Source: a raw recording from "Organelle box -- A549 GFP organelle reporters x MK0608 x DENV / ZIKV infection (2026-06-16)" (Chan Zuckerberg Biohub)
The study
Live human A549 lung adenocarcinoma cells, each well carrying one GFP organelle marker and one mCherry virus reporter, are filmed with or without dengue or Zika virus, and with MK-0608 (an inhibitor of viral genome replication) or its solvent DMSO.

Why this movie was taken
It is one of 9 fields of well B3, uninfected with 30 µM MK-0608, the drug-only control in a collection comparing infection and drug; nobody chose it for what it shows. Top left: GFP-tagged G3BP1 (stress granule marker), maximum projection that may not span the cells' whole depth. Top right: label-free phase, one plane. Bottom left: mCherry pAL40, a dengue infection sensor; from general knowledge, such sensors are anchored in the endoplasmic reticulum and enter the nucleus once the viral protease cuts them. Bottom right: merge, GFP green, mCherry magenta. Spinning-disk confocal, 0.353 µm per pixel. Four frames at 0, 6, 12 and 18 h after the first, so cells can move, divide or detach unseen. Fixed contrast, gamma 0.7; bright parts can saturate. No correction for bleaching, drift or focus. Fields of one well may overlap.

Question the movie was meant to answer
Without virus but with the drug, how do G3BP1, the sensor and the cells look, and does anything change over 18 h?

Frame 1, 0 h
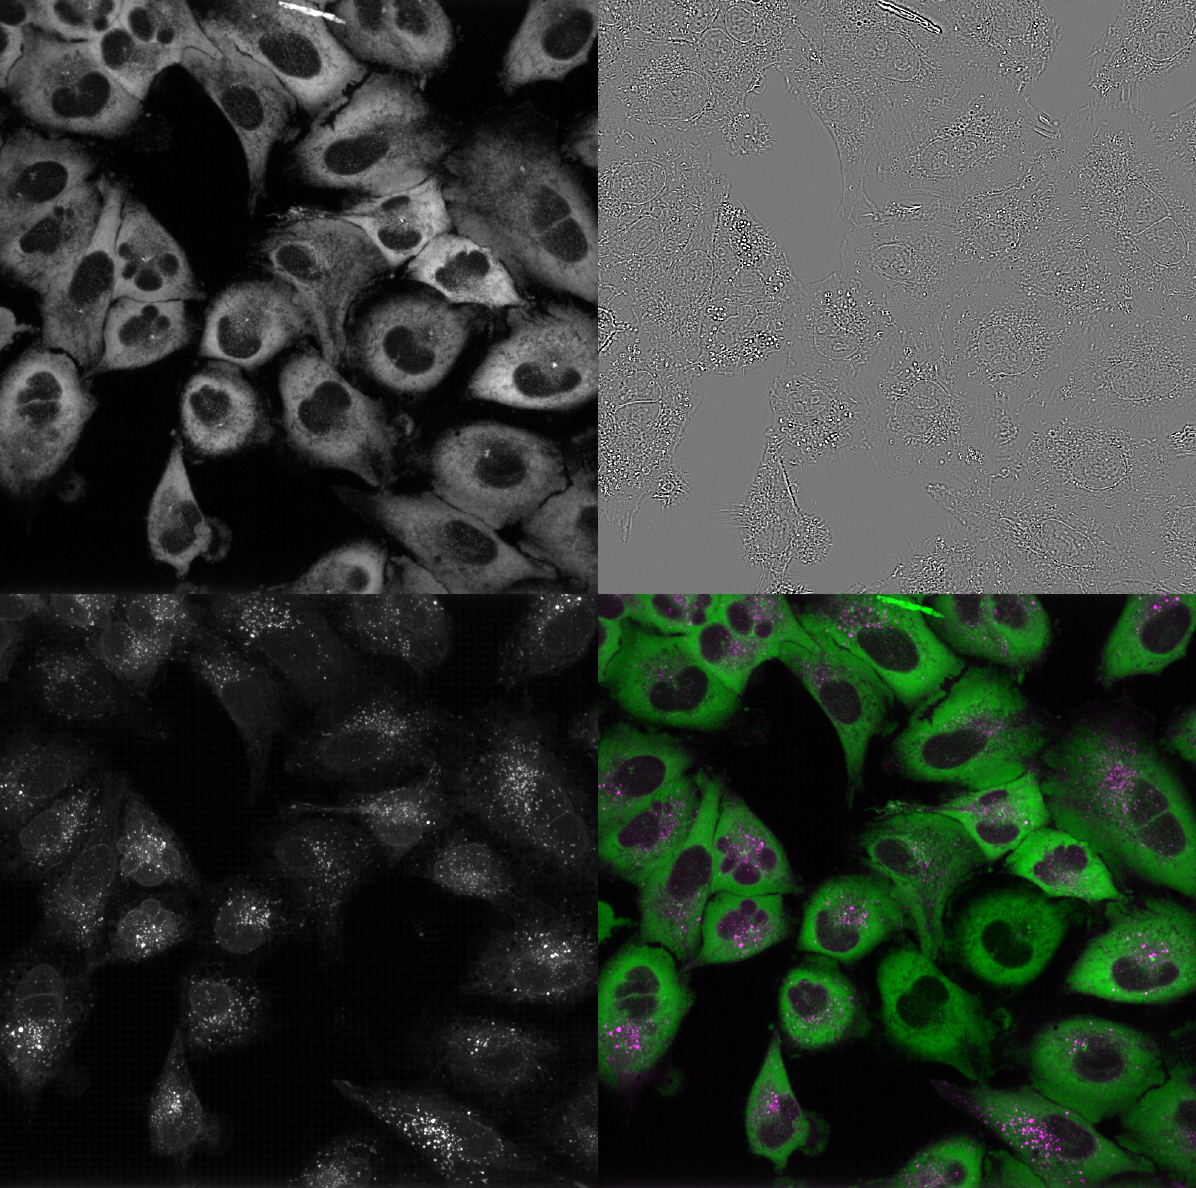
These A549 lung carcinoma cells carry two readouts. G3BP1 is a cytoplasmic RNA-binding protein; when stress stalls translation, it is known to condense with released mRNAs into stress granules. The dengue sensor should stay tethered to the ER until viral protease releases its mCherry to the nucleus. MK-0608 blocks viral genome replication, so without virus this well asks whether the drug alone disturbs either readout or the cells.

At 0 h the cells show no broad stress-granule response: G3BP1 is spread through the cytoplasm and largely excluded from nuclei. A few cells hold tiny specks beside the nucleus, often in its indentation, too few and small to look like a typical response; their identity is unclear. The sensor appears uncleaved, with faint reticular and nuclear-rim signal and no strong nuclear filling. Its bright perinuclear puncta are probably lysosomes, where mCherry resists degradation (PMC10085801), though aggregates would look similar. Two neighbouring cells have almost no sensor, so expression is uneven.

The cells are spread and attached, but many nuclei are lobed, paired or fragmented into several bodies, suggesting earlier failed division or missegregation. Uninfected DMSO fields also hold such nuclei at their first frame, so the drug is not needed to produce them and the line or its handling probably is the source.

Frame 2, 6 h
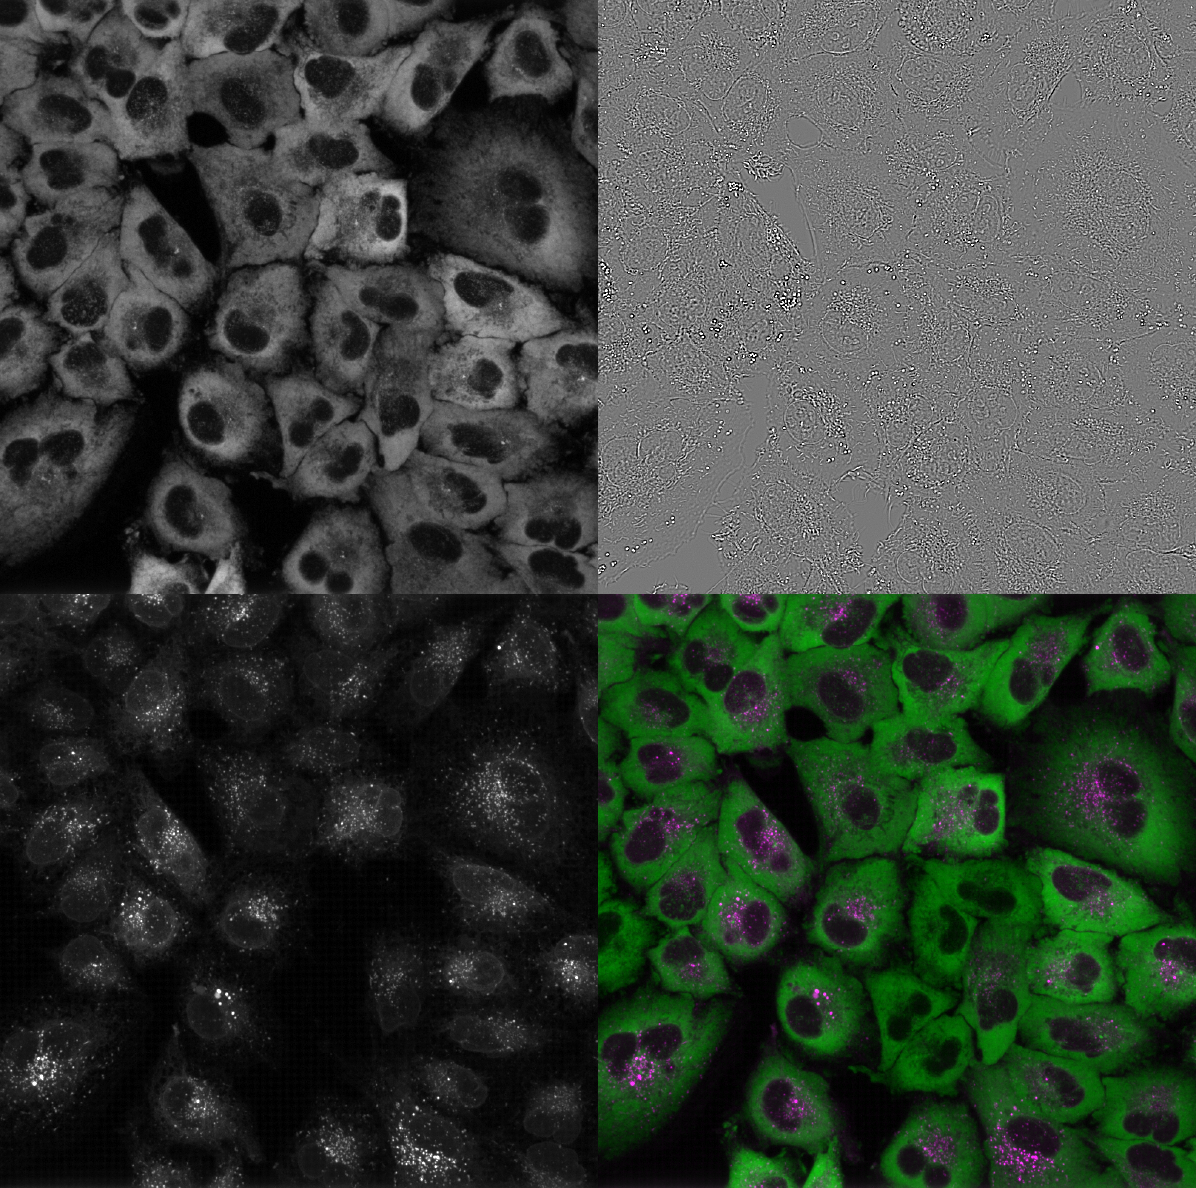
The cells keep proliferating and spreading under MK-0608, so the drug alone is not arresting growth. About 45 cells, generally smaller, now stand where about 32 did, and fill much of the open space. The best evidence is the pair almost lacking sensor: four such cells now sit in the same neighbourhood, with nuclei of roughly 110–130 µm² in place of two of about 185 and 225 µm², as expected if both divided and passed low expression to their daughters, though mitosis itself fell between frames and migration could contribute. Several of these probable daughters have bent or bilobed nuclei, so irregular nuclei seem to persist or re-form through division. In contrast, two large cells with paired nuclei, at opposite edges, appear to have spread flatter without dividing.

G3BP1 stays diffuse, with only sparse specks, so there is still no broad stress-granule response. Its cytoplasmic signal is about 10% dimmer, probably because the cells are flatter; fields in DMSO imaged the same way did not dim, so bleaching is an unlikely main cause. The sensor remains in the perinuclear puncta and faint nuclear rims without filling nuclei, consistent with no protease cleavage.

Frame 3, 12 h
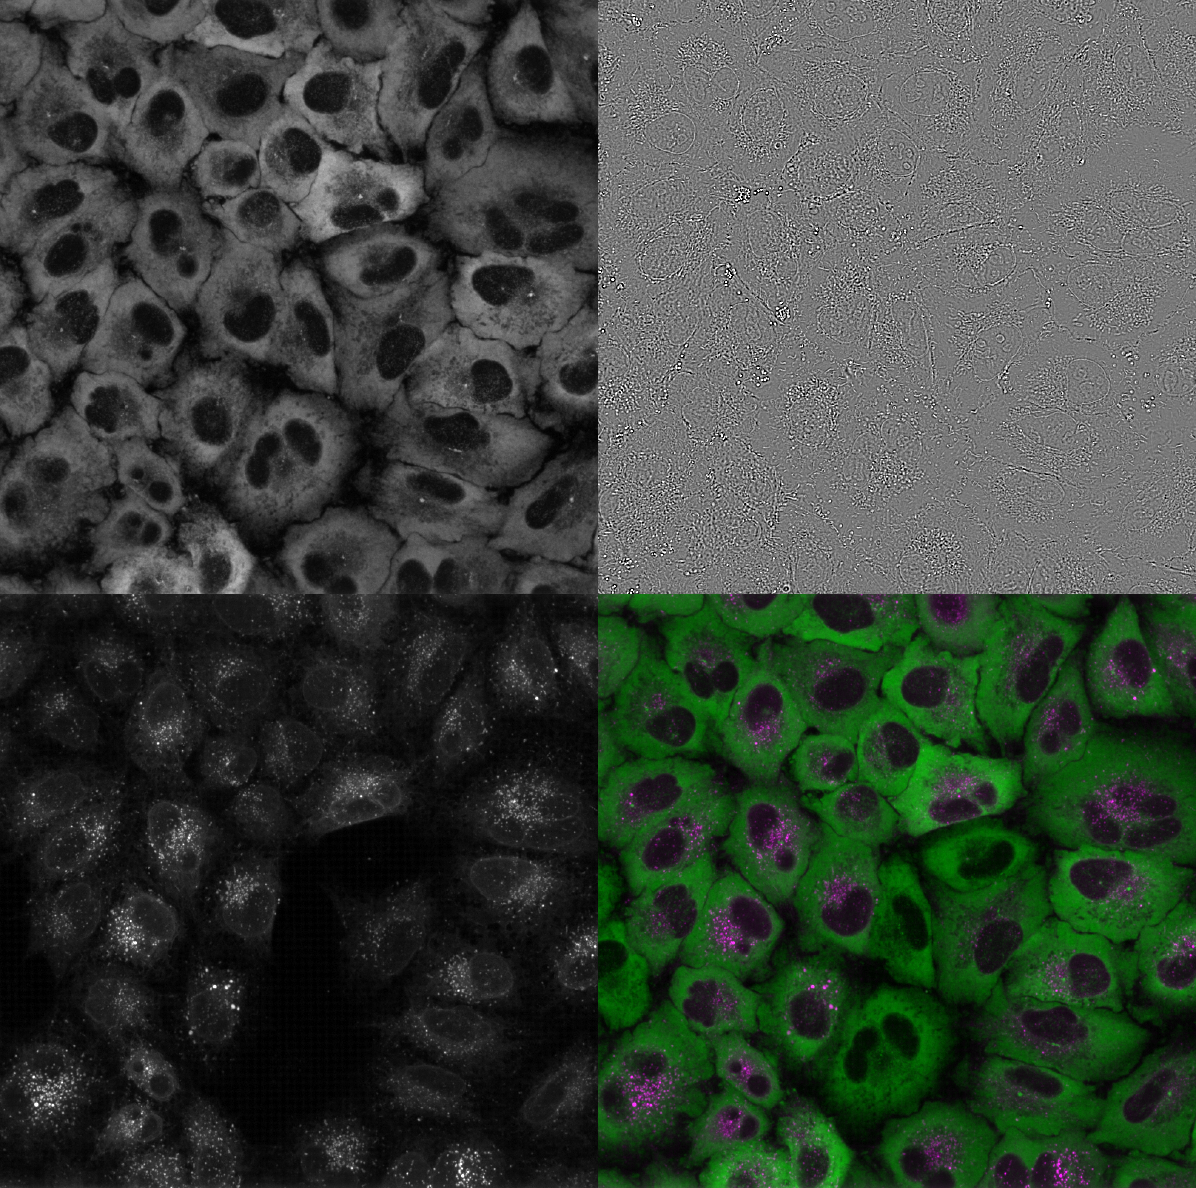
The clearest event is a probable late cytokinesis failure. Of the four sensor-low cells at 6 h, two remain single, while the lower two, apparently sisters and then separated by a boundary along their whole contact, are replaced by one large cell with a bilobed and an oval nucleus, still almost without sensor. Its nuclei total about 265 µm² against about 240 µm² for the pair, as expected if both nuclei now share one cytoplasm. Sisters joined by an unsevered bridge can merge again this way, in fibre-treated lung cancer cells 4 to 16 h into cytokinesis (PMC4891019); fusion after full separation is an alternative, and the merging itself was not caught.

The large cell at the edge now holds at least three nuclear bodies instead of two. Their total area has risen from about 270 to 440 µm², more than lobes merely separating would give, so mitosis without cell division is likelier, with nuclear flattening or fusion with a neighbour possible. Elsewhere, small neighbouring cells, some with extra nuclear bodies, suggest ordinary divisions, yet the field still holds about 45 cells, so spreading probably did most to close the remaining gaps.

G3BP1 stays diffuse with isolated specks, and the sensor stays on ER and puncta without filling nuclei. The drug alone thus triggers neither readout. Lobed and multi-part nuclei are also common in DMSO fields, so these defects need not come from the drug.

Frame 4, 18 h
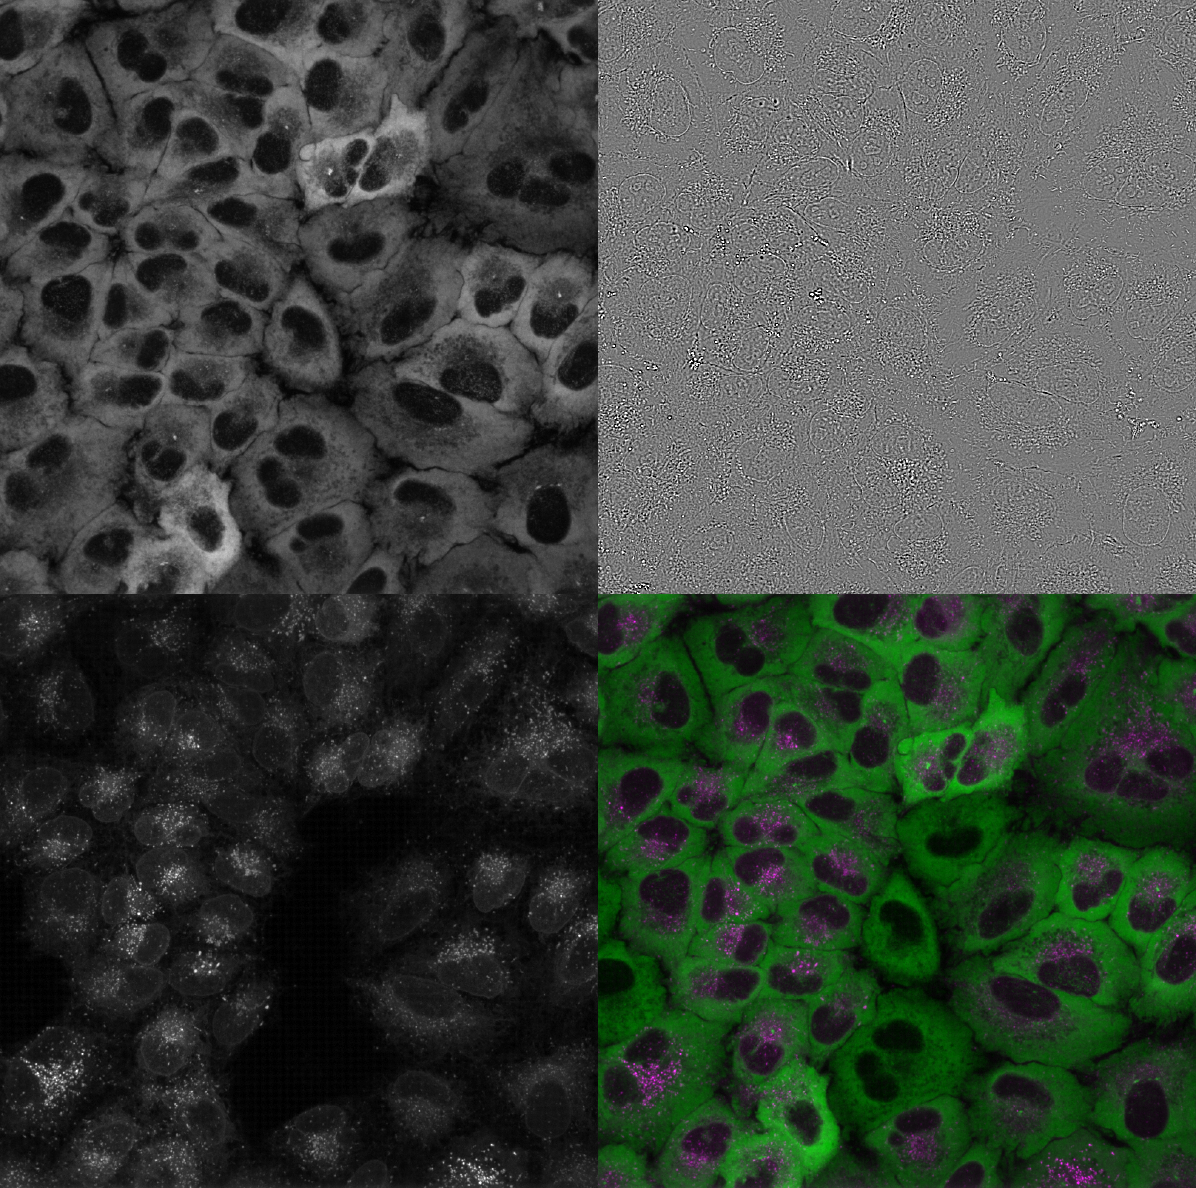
Division continues alongside persistent multinucleation, so failed cytokinesis is not the rule under MK-0608; the field now holds about 52 cells, up from about 45. The G3BP1-bright cell with several nuclear bodies has probably divided into two adjoining bright cells with separate clusters of sensor puncta. One has a single large nucleus, the other several bodies, as uneven chromosome segregation could produce. Another G3BP1-bright cell, next to the large multinucleate cell at the edge, is replaced by two smaller bright neighbours, probably daughters that inherited its high expression: its nucleus measured about 220 µm², theirs about 150 µm² each. Many small, tightly packed cells now occupy the region beside the sensor-low group, pointing to further divisions there, perhaps with some migration.

The sensor-low cell with a bilobed and an oval nucleus remains intact, as does the large cell with three nuclear bodies; both survive the interval without visible division. The other two sensor-low cells also stay single and low.

G3BP1 remains diffuse with isolated specks, and the sensor shows no nuclear filling. Across 18 h, drug-treated, uninfected cells therefore show neither broad stress-granule assembly nor sensor cleavage. Nuclear defects persist, but DMSO fields have them too; only counts could show whether the drug adds to them.

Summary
G3BP1 is a cytoplasmic RNA-binding protein that is known to condense into stress granules when translation stalls. The sensor is expected to stay on the ER until dengue protease frees its mCherry to enter the nucleus. With no virus and only MK-0608, both resting states held from 0 to 18 h. G3BP1 stayed diffuse with sparse specks, and the sensor stayed at nuclear rims and in perinuclear puncta, probably lysosomal.

The population changed more. Attached cells, many with lobed or multiple nuclei from the start, rose from about 32 at 0 h to 45 at 6 h, held near 45 at 12 h while spreading closed most gaps, and reached about 52 at 18 h, many of them small and packed. This points to proliferation, although every mitosis fell between frames and migration may contribute. Two sensor-low cells became four by 6 h; by 12 h two of these were replaced by one multinucleate cell, which persisted at 18 h. Cytoplasmic G3BP1 dimmed by about a fifth, probably through spreading or dilution; DMSO fields imaged the same way did not dim, so bleaching is an unlikely main cause.

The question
The movie answers most of the question. It is clear on the reporters: all four frames show diffuse G3BP1 without broad stress-granule assembly and sensor without nuclear filling, so 30 µM MK-0608 alone triggered neither lasting response here. Both readouts can respond: in a dengue-infected DMSO field the sensor filled most nuclei by 12 h and a few cells held many bright G3BP1 granules. Granules that formed and dissolved within six hours would be missed. Cells survived, spread and apparently divided, best seen by comparing 0 with 6 h and 12 with 18 h, so the drug did not broadly arrest growth. It may still have slowed it. Abnormal nuclei were present at 0 h and persisted; two uninfected DMSO fields show them too, so the drug is not required for them, though counts would be needed to exclude a smaller contribution.

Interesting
1. Sister cells may rejoin late. Two sensor-low neighbours, fully bounded at 6 h, gave way to one multinucleate cell at 12 h whose nuclear area nearly matched their sum (about 265 against 240 µm²). This suggests regression of an unsevered bridge, as filmed in fibre-treated lung cancer cells (PMC4891019); cell fusion or rearrangement of neighbours could look similar. Confidence is moderate. Imaging every 5–10 minutes with membrane and midbody markers, with drug and DMSO, would test this.

2. Low sensor expression appears heritable. The sensor-low group kept its state through probable division and to 18 h, as transgene loss or silencing would produce. Such cells could read as uninfected even when infected. Confidence is fairly high for persistence, low for cause. Sorting low cells, then genotyping and infecting them with viral antigen staining, would test it.

3. G3BP1 specks often sit beside the nucleus, sometimes in its indentation, and DMSO cells have them too, so they are not a drug response. They could mark the centrosome region, small RNA granules or overexpression aggregates. Confidence is low. Staining for pericentrin, endogenous G3BP1 and poly(A) RNA would distinguish these, with arsenite as a positive control.

